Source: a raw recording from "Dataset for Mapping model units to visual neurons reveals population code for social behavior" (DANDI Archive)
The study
Lobula columnar (LC) neurons carry visual signals from the fruit fly's optic lobe to its central brain, where the axons of each type converge in one optic glomerulus. The authors ask how LC types together encode the sight of a female and guide male courtship, using a network model, behaviour with LC types silenced, and calcium imaging.

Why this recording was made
It is one of many measuring visual responses of five LC types (LC6, LC11, LC12, LC15, LC17; which one is not named here). A head-fixed male, 4-7 days old, on an air-supported ball faces moving spots and an animated female on a screen to its right. Stimulus times are not recorded. Single-plane two-photon imaging of GCaMP6f (brighter with calcium) in the right-hemisphere axon terminals. Left: background-subtracted fluorescence. Right: smoothed rise above each pixel's 25th percentile in the clip, black 0 to white 45 raw units. An unselected 59.7 s excerpt, 200 frames about 0.3 s apart, each averaging 15 raw frames. Sideways motion was corrected; depth motion and bleaching were not. Speckle is photon noise. Scale unknown; view may be rotated or mirrored.

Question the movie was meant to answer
Does calcium in this glomerulus change during the visual session, and if so when, where and how strongly?

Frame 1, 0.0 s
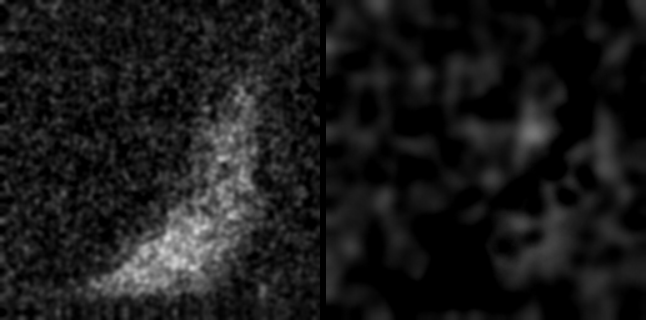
The crescent of GCaMP6f signal is an optic glomerulus, where the axons of one lobula columnar type, known to number tens to over a hundred cells, bundle together and synapse onto central-brain neurons. Each LC cell's dendrites sample a small patch of visual space in the lobula. When a preferred feature, such as a small moving object or a looming shape, crosses that patch, the cell depolarises, voltage-gated calcium channels open at its terminals, and the incoming calcium both triggers transmitter release and brightens GCaMP6f. In most glomeruli the retinal map is largely lost, so terminals from different parts of the visual field intermingle, and a visual response would be expected to spread broadly across the neuropil. The experiment asks which moving spots and fictive-female motions drive this population in the male.

At this moment the terminals appear close to rest. Their fluorescence outlines the neuropil, strongest in its broad end and thinner along the narrow arm, but that probably reflects axon density, indicator level and the optical plane as much as activity. The rise map is mostly dark over the glomerulus; one modest patch in the narrow arm could be weak local calcium or photon noise, and only its persistence or growth could tell.

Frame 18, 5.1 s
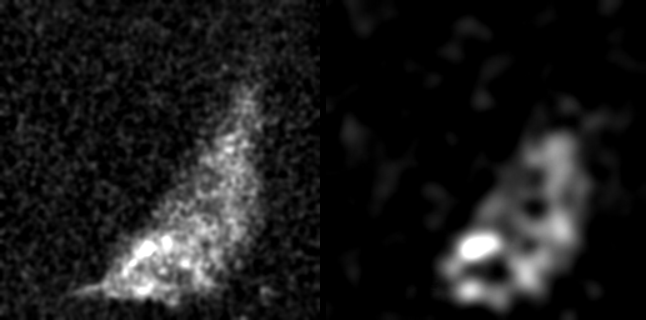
Calcium has probably risen in many of the LC terminals within the last 0.3 s: the neuropil is at baseline at 4.8 s, and by 5.1 s the broad end is about a third brighter. The GCaMP6f rise covers much of the neuropil, from the broad end into the arm, which fits many axons being driven together by a visual feature. It is uneven. One compact site in the broad end gains about half its resting brightness, so it could be a cluster of strongly driven boutons, while neighbouring pockets hardly change.

Earlier changes were of other kinds. At 1.2-1.5 s the broad end and arm dimmed while a long process brightened beyond the pointed tip, and the brain also jumped sideways, so the plane probably slid off the dense terminals; the outline was back by 1.8-2.1 s. From 2.1 to 3.3 s the surround darkened gradually and then recovered by 3.9 s. Weak rises along the arm and outer flank at 2.1-2.4 s were only slightly above this falling background, and the early patch in the narrow arm was gone by 0.6 s.

No sideways jump accompanies the 5.1 s rise, so calcium is likelier than movement, although the fuller outline leaves some room for a depth change. A return to baseline with unchanged anatomy would favour calcium.

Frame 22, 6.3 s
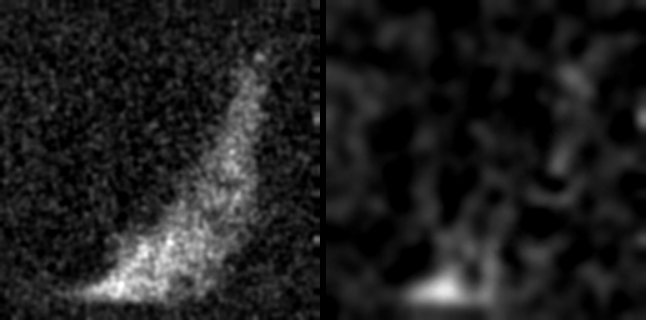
The LC terminals have mostly returned toward baseline about 1.2 s after the broad rise, as expected if the drive ended, calcium was pumped out and buffered, and GCaMP6f released its calcium. The fall is uneven. The rise across the middle of the neuropil and the arm weakens by 5.4 s and is largely gone by 6.0 s, while the compact bright spot in the broad end dims but persists to 6.0 s and is lost only by 6.3 s. That spot could be a cluster of boutons that were driven harder or longer.

The anatomy did not stay the same, so the test I proposed gives a mixed answer. The arm now reaches further and the thin process at the tip has thickened into a wedge, which holds the strongest remaining rise. Labelled axons shifting into previously dark pixels probably explain much of that rise, though local calcium entry remains possible. A brief calcium response combined with brain movement fits best.

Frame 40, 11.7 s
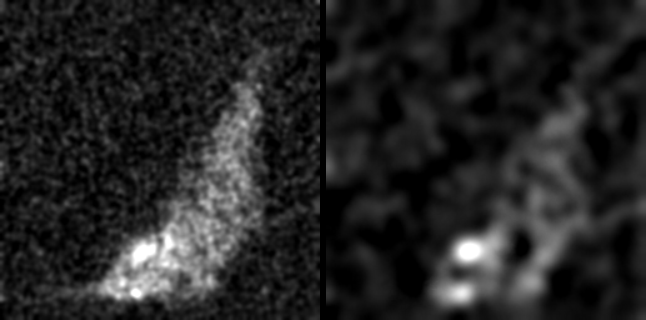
Calcium has probably risen again in the LC terminals, most strongly in a few of them. For about 4 s the population stayed near rest: the wedge at the tip had lost its rise by 7.2 s and only weakly reappeared around 8.1-8.7 s, and the faint patches elsewhere did not persist. A weak rise spread across the broad end by 10.8 s. By 11.7 s two compact sites there outshine everything else, while the rest of the neuropil, including the arm, rises modestly and a pocket between them stays dark.

The stronger site lies where the strongest site was at 5.1 s. Its return suggests that the same boutons are being driven again, either because their axons have receptive fields the stimulus favours or because they respond or express the indicator more strongly. The closeness of the two sites need not mean neighbouring points in visual space.

The pointed tip has shortened a little, so a small depth change is possible. But the brain shows no sideways jump, and depth movement would less easily produce the accompanying broad rise. Whether the sites fade in place will help separate the two.

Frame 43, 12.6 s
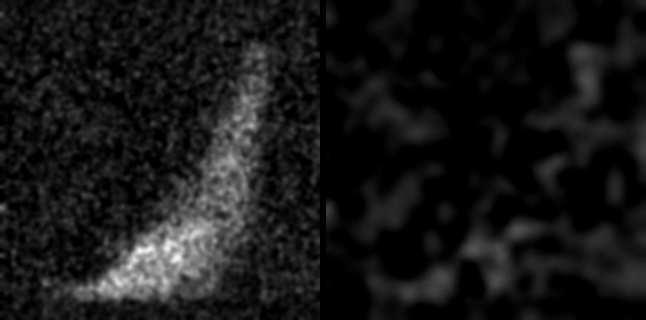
The LC terminals have returned close to baseline, ending a response that peaked near 12.0 s, when the broad end was more than a quarter brighter than at rest. At that point the stronger compact site was still bright while the second site had begun to dim, and the rise had strengthened in the arm and in a ring around the dark pocket. By 12.3 s the strong site had dimmed without moving, as expected if drive to those boutons was ending and calcium was being cleared, and by 12.6 s it is nearly gone.

The fading in place supports calcium. Across the broad end the rise roughly halves by 12.3 s and nearly disappears by 12.6 s, a course GCaMP6f can follow. The arm narrows slightly in the last step, so a small depth change may have hastened it, but the brain shows no sideways jump. The weak rise outside the glomerulus also drops, so part of the faint, broad signal was probably not calcium in these axons.

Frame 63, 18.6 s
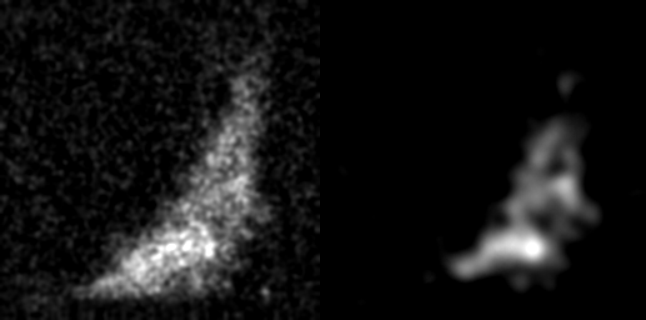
A subset of the LC terminals has now taken up calcium strongly. The rise begins at 18.3 s along the outer flank and arm base, and by 18.6 s the GCaMP6f rise fills a curved band in the broad end, brightest beside the arm's base. A second site on the arm's flank and much of the arm brighten too; the arm is now about 40% above rest, proportionally more than the broad end, whose lower edge hardly changes. The compact site that led at 5.1 and 12.0 s does not lead here, and the overall pattern is unlike those responses, so a different stimulus or position may have driven a different mix of axons.

The surround, which holds no labelled axons, darkens from 18.3 s as the axons brighten. Stray light therefore cannot explain the rise, and subtracting it makes the response larger. If that light leaks from the screen, the darkening may mark a stimulus, such as a growing dark object, but the movie does not show the screen.

Until 18.0 s the population stayed near rest, apart from weak rises along the arm at 13.2-14.7 s. At 15.3, 15.9 and 16.8 s the tip brightened sharply as the outer broad end and arm dimmed and the brain jumped sideways, so those flashes were the plane sliding, not calcium. Nothing like them occurs at 18.6 s.

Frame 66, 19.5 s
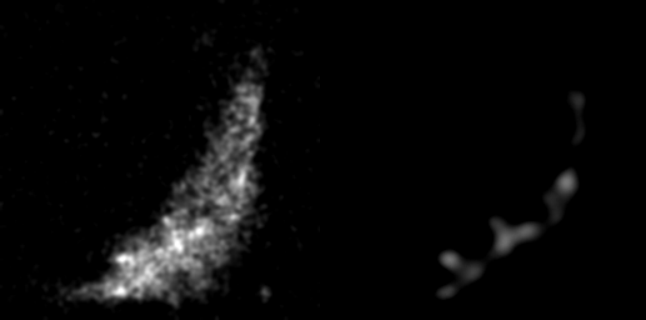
The LC terminals stay active for longer than the rise map suggests, and their activity moves across the glomerulus before it ends. The surround keeps darkening through these frames, which pulls the whole map down; measured against the surround, the broad end holds its rise steadily from 18.6 to 19.2 s. Within it the leading sites move from beside the arm's base at 18.6 s, through the middle at 18.9 s, to a branching chain nearer the pointed tip at 19.2 s, while the outer flank fades. This could be one set of axons after another being recruited as a stimulus grows or moves. The brain was slightly displaced at 18.3-18.9 s but not at 19.2 s, so some of the rearrangement may be different boutons entering the plane.

The arm falls gradually, and at 19.2 s it is still clearly above rest relative to the surround, not back at baseline. Between 19.2 and 19.5 s the chain dims with its layout almost unchanged and the broad end's rise halves, as expected if drive had ended and calcium was being cleared.

The surround falls to the floor of the display by 19.5 s, so the remaining rise is a minimum.

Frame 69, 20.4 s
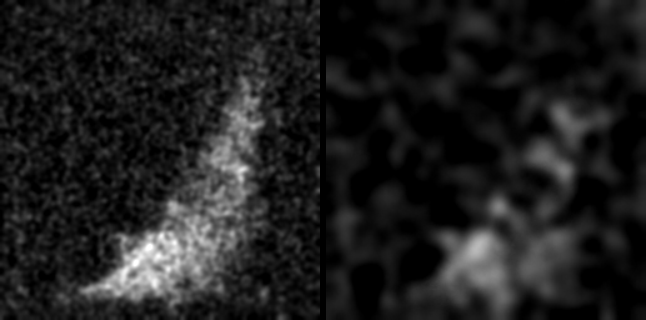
Some of the LC terminals have probably become active again less than a second after the last response ended. At 19.8 s nearly all the rise was gone, though the surround was then at its darkest and hides any weak remainder. By 20.1 s, with the surround still dark, GCaMP6f has brightened at two adjoining sites in the broad end, toward its pointed tip, and at one in the arm. Stray light cannot explain this step. The strongest site lies where the compact sites at 5.1 and 12.0 s did, and the overall pattern resembles those responses and not the one at 18.6 s, so the same favoured boutons were probably driven again.

At 20.4 s the surround returns within 0.3 s to its usual level. This restores the faint, broad signal that the darkness had been hiding, so most of the apparent spread between 20.1 and 20.4 s is light and not new recruitment. It does not inflate the response, because the surround is now normal: the broad end is still about a fifth above rest.

The surround therefore darkened gradually from 18.3 s and recovered abruptly at 20.4 s. That course would fit a dark object growing on the screen and then vanishing; if so, the axons answered both while it grew and near its end, but the stimulus itself is not recorded.

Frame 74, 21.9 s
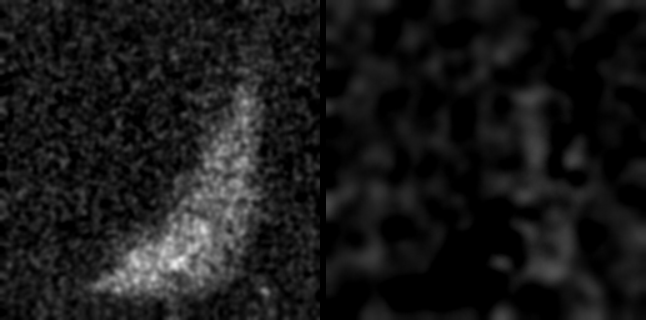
The LC terminals return close to rest over about 1.2 s, probably as visual drive ends and calcium is pumped out and buffered. By 20.7 s the broad GCaMP6f rise has halved and shrunk to a few compact sites in the broad end, perhaps boutons that were driven harder. By 21.0 s those sites have merged into a weaker band, and by 21.3 s the broad end is at baseline. The surround is steady at its usual level throughout, so falling stray light does not explain this decline.

The arm shows a few faint spots at 21.0 and 21.3 s, but its total signal changes too little to count as a second activation. At 21.9 s the broad end dips below its usual brightness and shows no rise near the pointed tip. The brain is slightly displaced then, in the direction opposite to the jumps that brighten the tip, so a shifted plane probably explains the dip and it need not mean inhibition.

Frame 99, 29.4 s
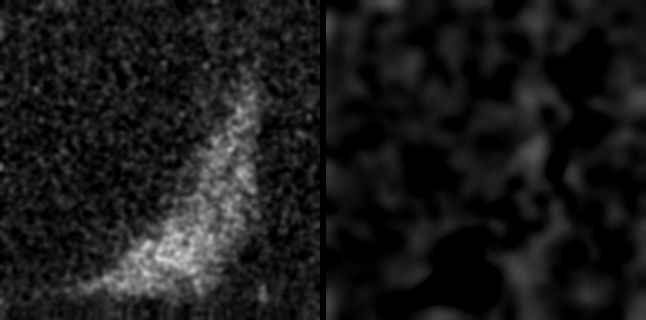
The LC terminals stay at rest as a population throughout these 7.5 s, with no broad GCaMP6f rise like those at 11.7 or 18.6 s at any moment. The surround is unusually steady too. Either no effective feature crossed their receptive fields, or responses were too weak to exceed the noise. The silence shows that the terminals are not simply firing in bursts all the time.

Two small local rises stand out. At 24.3-24.6 s one appears at the pointed tip as the tip reaches further, and it has receded by 24.9 s. At 27.0 s another appears on the outer flank near the arm's base, where the outline bulges. Both probably reflect labelled axons shifting into the plane, though weak calcium entry is possible.

The broad end, the tip and the upper arm become gradually dimmer between about 26 and 29.4 s. The brain sits slightly displaced through most of this stretch, in the same direction as at 21.9 s, so a changed plane fits the dimming better than inhibition.

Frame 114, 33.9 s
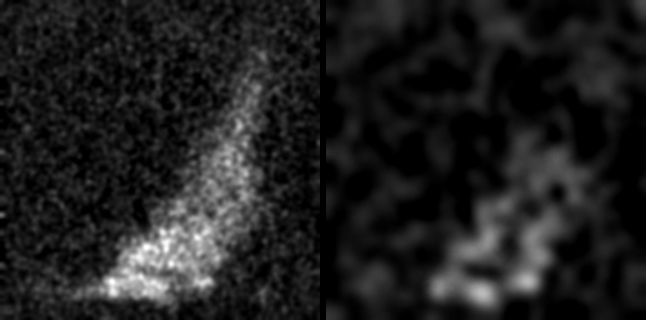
The LC terminals have probably been driven together again, ending more than ten seconds at rest. Weak rises near the arm's base and flank at 30.0 and 31.8 s did not persist. By 33.9 s the GCaMP6f rise fills most of the broad end and continues more weakly into the lower arm, while the upper arm hardly changes. The surround is at its usual level, so stray light does not explain this.

The onset is tied to movement. At 33.6 s the tip brightened, the broad end and arm dimmed, and the brain was displaced sideways; 0.3 s later it is back in place and the broad end stands about a fifth above rest. The return from a shifted plane restores the usual brightness but should not exceed it, so calcium is the better explanation for the excess. Movement and response may share a cause, such as the fly reacting to something it saw.

The strongest sites lie along the broad end's lower edge, which barely took part at 18.6 s, with two bands enclosing a quieter pocket. The overall pattern resembles the responses at 5.1 and 12.0 s more than the one at 18.6 s. A dark gap sets off the lower edge, so a slightly different plane may favour some boutons there.

The region near the tip that showed no rise at 29.4 s now brightens, so its silence was not lasting.

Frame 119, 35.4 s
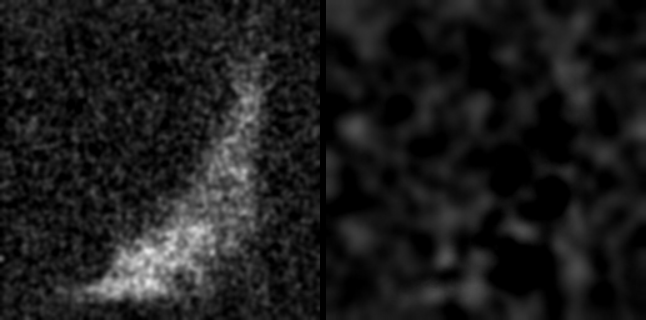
The LC terminals stay active for at least 0.6 s and then return close to rest, probably because visual drive ended and calcium was cleared. At 34.2 s the GCaMP6f rise reaches further up the arm, and by 34.5 s, when the broad end peaks at about a quarter above rest, it has weakened in the arm. Two compact sites toward the pointed tip are then the strongest. One of them lies where the leading site was at 5.1 and 12.0 s, so the same favoured boutons were probably driven again. The two bands around the quieter pocket persist. The rise keeps growing over three frames in which the brain shows no sideways displacement, so a shift alone explains this response poorly.

The decline is abrupt: about three quarters of the rise disappears between 34.5 and 34.8 s, and only a weak remnant in the broad end is left at 35.1 s. GCaMP6f can dim nearly that fast, but a small depth change may have helped. By 35.4 s the outer lower part of the broad end is dimmer and shows no rise, perhaps because the plane shifted; inhibition cannot be inferred.

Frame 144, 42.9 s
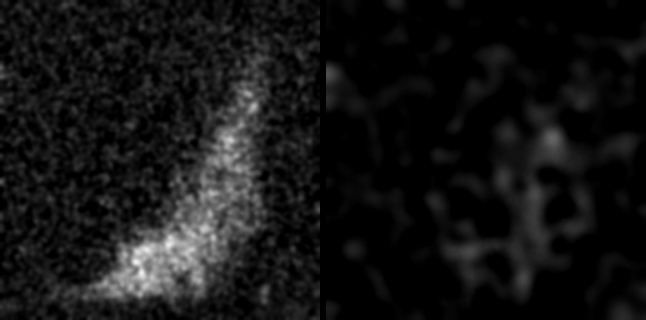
The LC terminals stay near rest as a population, so they were probably not driven together by any strong feature; the clearest event is movement. At 35.7-36.0 s the arm and outer broad end dim by about half while a long process beyond the pointed tip becomes the brightest structure, and the brain jumps sideways. By 36.3 s the usual outline and brightness are back. Inhibition would not reshape the neuropil, so the plane probably slid off the dense terminals onto a labelled process.

Smaller versions follow. A narrow band of GCaMP6f rise along the lower edge near the tip comes and goes, present at 36.6, 37.8, 39.0-39.3 and 42.3-42.6 s and absent between and at 42.9 s. Its flicker, its place at an edge and the longer tip seen with it fit axons slipping in and out of the plane better than calcium held in a few boutons.

From 40.5 to 42.6 s the broad end sits slightly above baseline in most frames, and at 42.9 s a weak branching rise links it to the lower arm. This could be weak recruitment of many axons, but it is barely above noise.

The dark gap near the lower edge is back at 40.5 and 42.9 s without a strong rise, so a similar plane alone does not reproduce the 33.9 s response.

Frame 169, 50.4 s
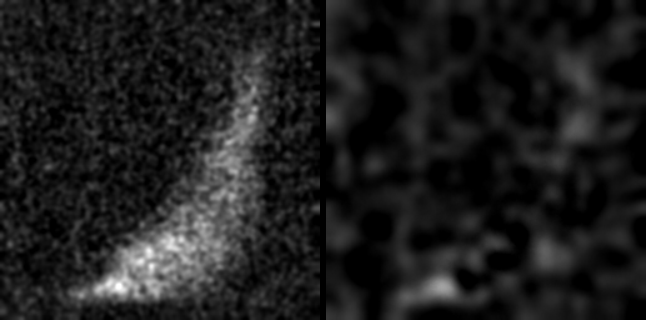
A small group of LC terminals probably took up calcium briefly at 43.2-43.5 s; otherwise the population stays near rest to 50.4 s. At 43.2 s the GCaMP6f rise is strongest at the compact site that led at 5.1 and 12.0 s, with a weaker spot in the arm, and at 43.5 s it spreads into two bands around a quieter pocket. The broad end is then about 15% above rest, and by 43.8 s the broad rise is gone. The same place and a similar layout suggest that the same favoured axons were driven again, more weakly. A small displacement begins at 43.5 s, after the compact site has lit, so movement alone is an unlikely cause.

What recurs afterwards is a rise near the pointed tip, strong at 43.8, 47.7 and 50.1 s and weaker around them. The brain is slightly displaced sideways at each of these moments, and the tip looks longer or sharper. The brain is probably shifting and moving the same axons in and out of the plane, though repeated calcium entry in a few boutons would also brighten the tip.

The faint rise spanning the arm's base at 45.3 s is no larger than the noise and is poor evidence for activity.

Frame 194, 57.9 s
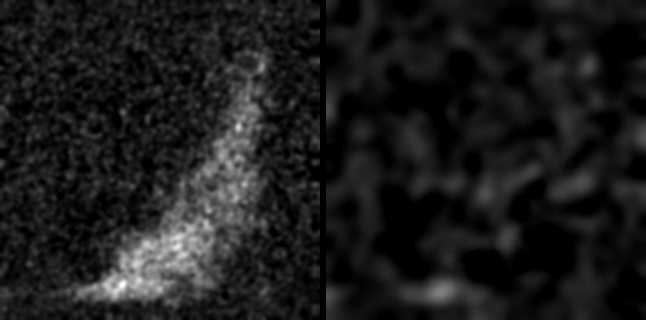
The fly's brain moved sharply at 55.2-55.5 s, the largest shift so far, while the LC terminals show one brief response, at 53.1 s. At that moment the broad end brightens by about 15% in two bands, including the compact site that led at 5.1, 12.0 and 43.2 s, and the rise is gone 0.3 s later. The brain shows no displacement then, so brief calcium entry in the same favoured axons is likely, though a one-frame event remains uncertain.

At 55.5 s the broad end loses well over a third of its signal and the arm about half, while a long process extends from the pointed tip and gives the strongest rise, and the brain is displaced sideways. By 55.8 s the usual outline and near-normal brightness are back. Inhibition would not reshape the neuropil, so the plane probably slid off the dense terminals onto a labelled process, perhaps the axon bundle joining the glomerulus. A smaller jump of this kind occurs at 52.2 s, and the tip rises at 54.0 and 57.9 s fit still smaller ones.

These jumps dim the broad end. Small displacements the other way, at 0.0, 21.9 and 27-30 s, left it dim as well. The movements that can be recognised therefore do not produce broad rises like those at 5.1, 18.6 or 33.9 s, which strengthens calcium as their cause. The slightly brighter surround at 54.0-54.9 s makes faint patches there poor evidence for activity.

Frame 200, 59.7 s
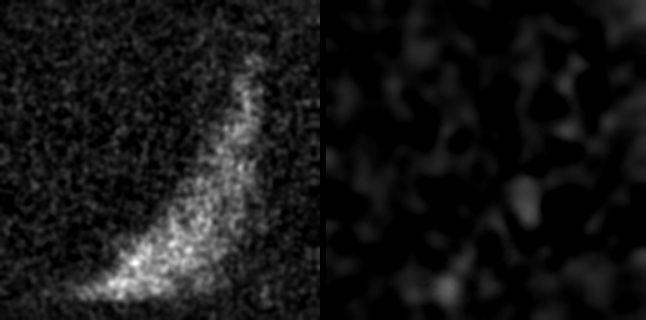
A small group of LC terminals in the broad end probably took up calcium weakly and briefly, with the whole broad end only about a tenth above rest. The GCaMP6f rise forms a patchy ring around a quieter pocket at 59.1 s, becomes an arch at 59.4 s and is mostly gone by 59.7 s. The surround is slightly darker than usual, which argues against stray light. The strongest spot at 59.1 s lies where the leading site was at 5.1, 12.0, 34.5, 43.2 and 53.1 s, so the same axons are probably recruited repeatedly, although the sites rearrange between frames and a small depth shift could contribute.

Before this, the tip band strengthens at 58.2 s as the tip lengthens and fades by 58.5 s as it shortens, again fitting movement. The isolated spot near the arm's base at 59.7 s is new and cannot be told from noise.

Across the excerpt, the best evidence for driven activity is the set of broad rises at 5.1, 12.0, 18.6 and 33.9-34.5 s, each lasting about a second. The one at 18.6 s has its own pattern and begins as the surround darkens. Without stimulus times, their visual cause remains unproven.

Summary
Each LC axon carries signals from a small patch of visual space into this glomerulus. There, calcium entering the terminals triggers transmitter release and brightens GCaMP6f. For most of the minute the terminals stayed near rest, without a single broad rise from about 21.5 to 33.6 s, and were interrupted by brief rises across much of the population. Relative to the surround, the broad end rose by about a third at 5.1 s, by more than a quarter at 12.0 s and by about a quarter at 34.5 s, each time returning within about a second. One compact site led or nearly led all three, and led again in weaker events at 20.1, 43.2, 53.1 and 59.1 s. At 18.6 s a different pattern appeared, with the arm about 40% above rest and the leading sites moving toward the pointed tip over 0.6 s. It began as the surround darkened, and the darkness ended abruptly at 20.4 s. Sharp dimming with a bright process at the tip, at 1.5, 15.9, 36.0 and 55.5 s and more weakly at other times, reflects the brain moving, because it was displaced sideways at the same moments.

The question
Largely answered for when and where. Calcium in these terminals probably does change, most convincingly at 5.1, 12.0, 18.6 and 33.9-34.5 s, when the rise covered much of the broad end and reached the arm. Stray light does not explain these rises: the surround was steady or darker. Nor do the recognisable movements, since displacement in either direction dimmed the broad end or left it unchanged. Depth movement without sideways displacement cannot be excluded, and at 33.9 s the rise followed a jump by 0.3 s. Strength was about a quarter to a third over the broad end and about half at the strongest site, measured above the subtracted background and so only approximate. The events at 20.1-20.4, 43.2-43.5, 53.1 and 59.1 s are weaker and less certain. Without stimulus times or a named LC type, the movie cannot show which visual feature, if any, drove the responses.

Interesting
1. The 18.6 s response differs in place from all the others and coincides with a gradual darkening of the surround that ends abruptly. Other recordings of this study show similar dark episodes, several with a rise in the axons and at least one without. The stray light may come from the screen and mark a stimulus such as a growing dark object. Confidence is moderate that the darkening is light and low that it is a loom. Aligning the surround signal with the stimulus log would test this.

2. The same compact site led or took part in at least seven events. It might be a few axons with favoured receptive fields, or boutons with more indicator or release sites. Most LC axons show no detectable retinotopy in their glomerulus [PMC5293491], though LC6 keeps traces of it [PMC9849133]. I am fairly confident of the recurrence, not of its cause. Showing spots at known positions while imaging the volume would separate the two.

3. The brain jumped repeatedly, and at 33.6 s a jump came just before a response. The fly may have been moving, and its behavioural state may also alter LC output. I am fairly sure of the jumps but only guessing at the link. Ball tracking alongside a calcium-insensitive red marker, with trials in darkness, could separate movement, state and vision.

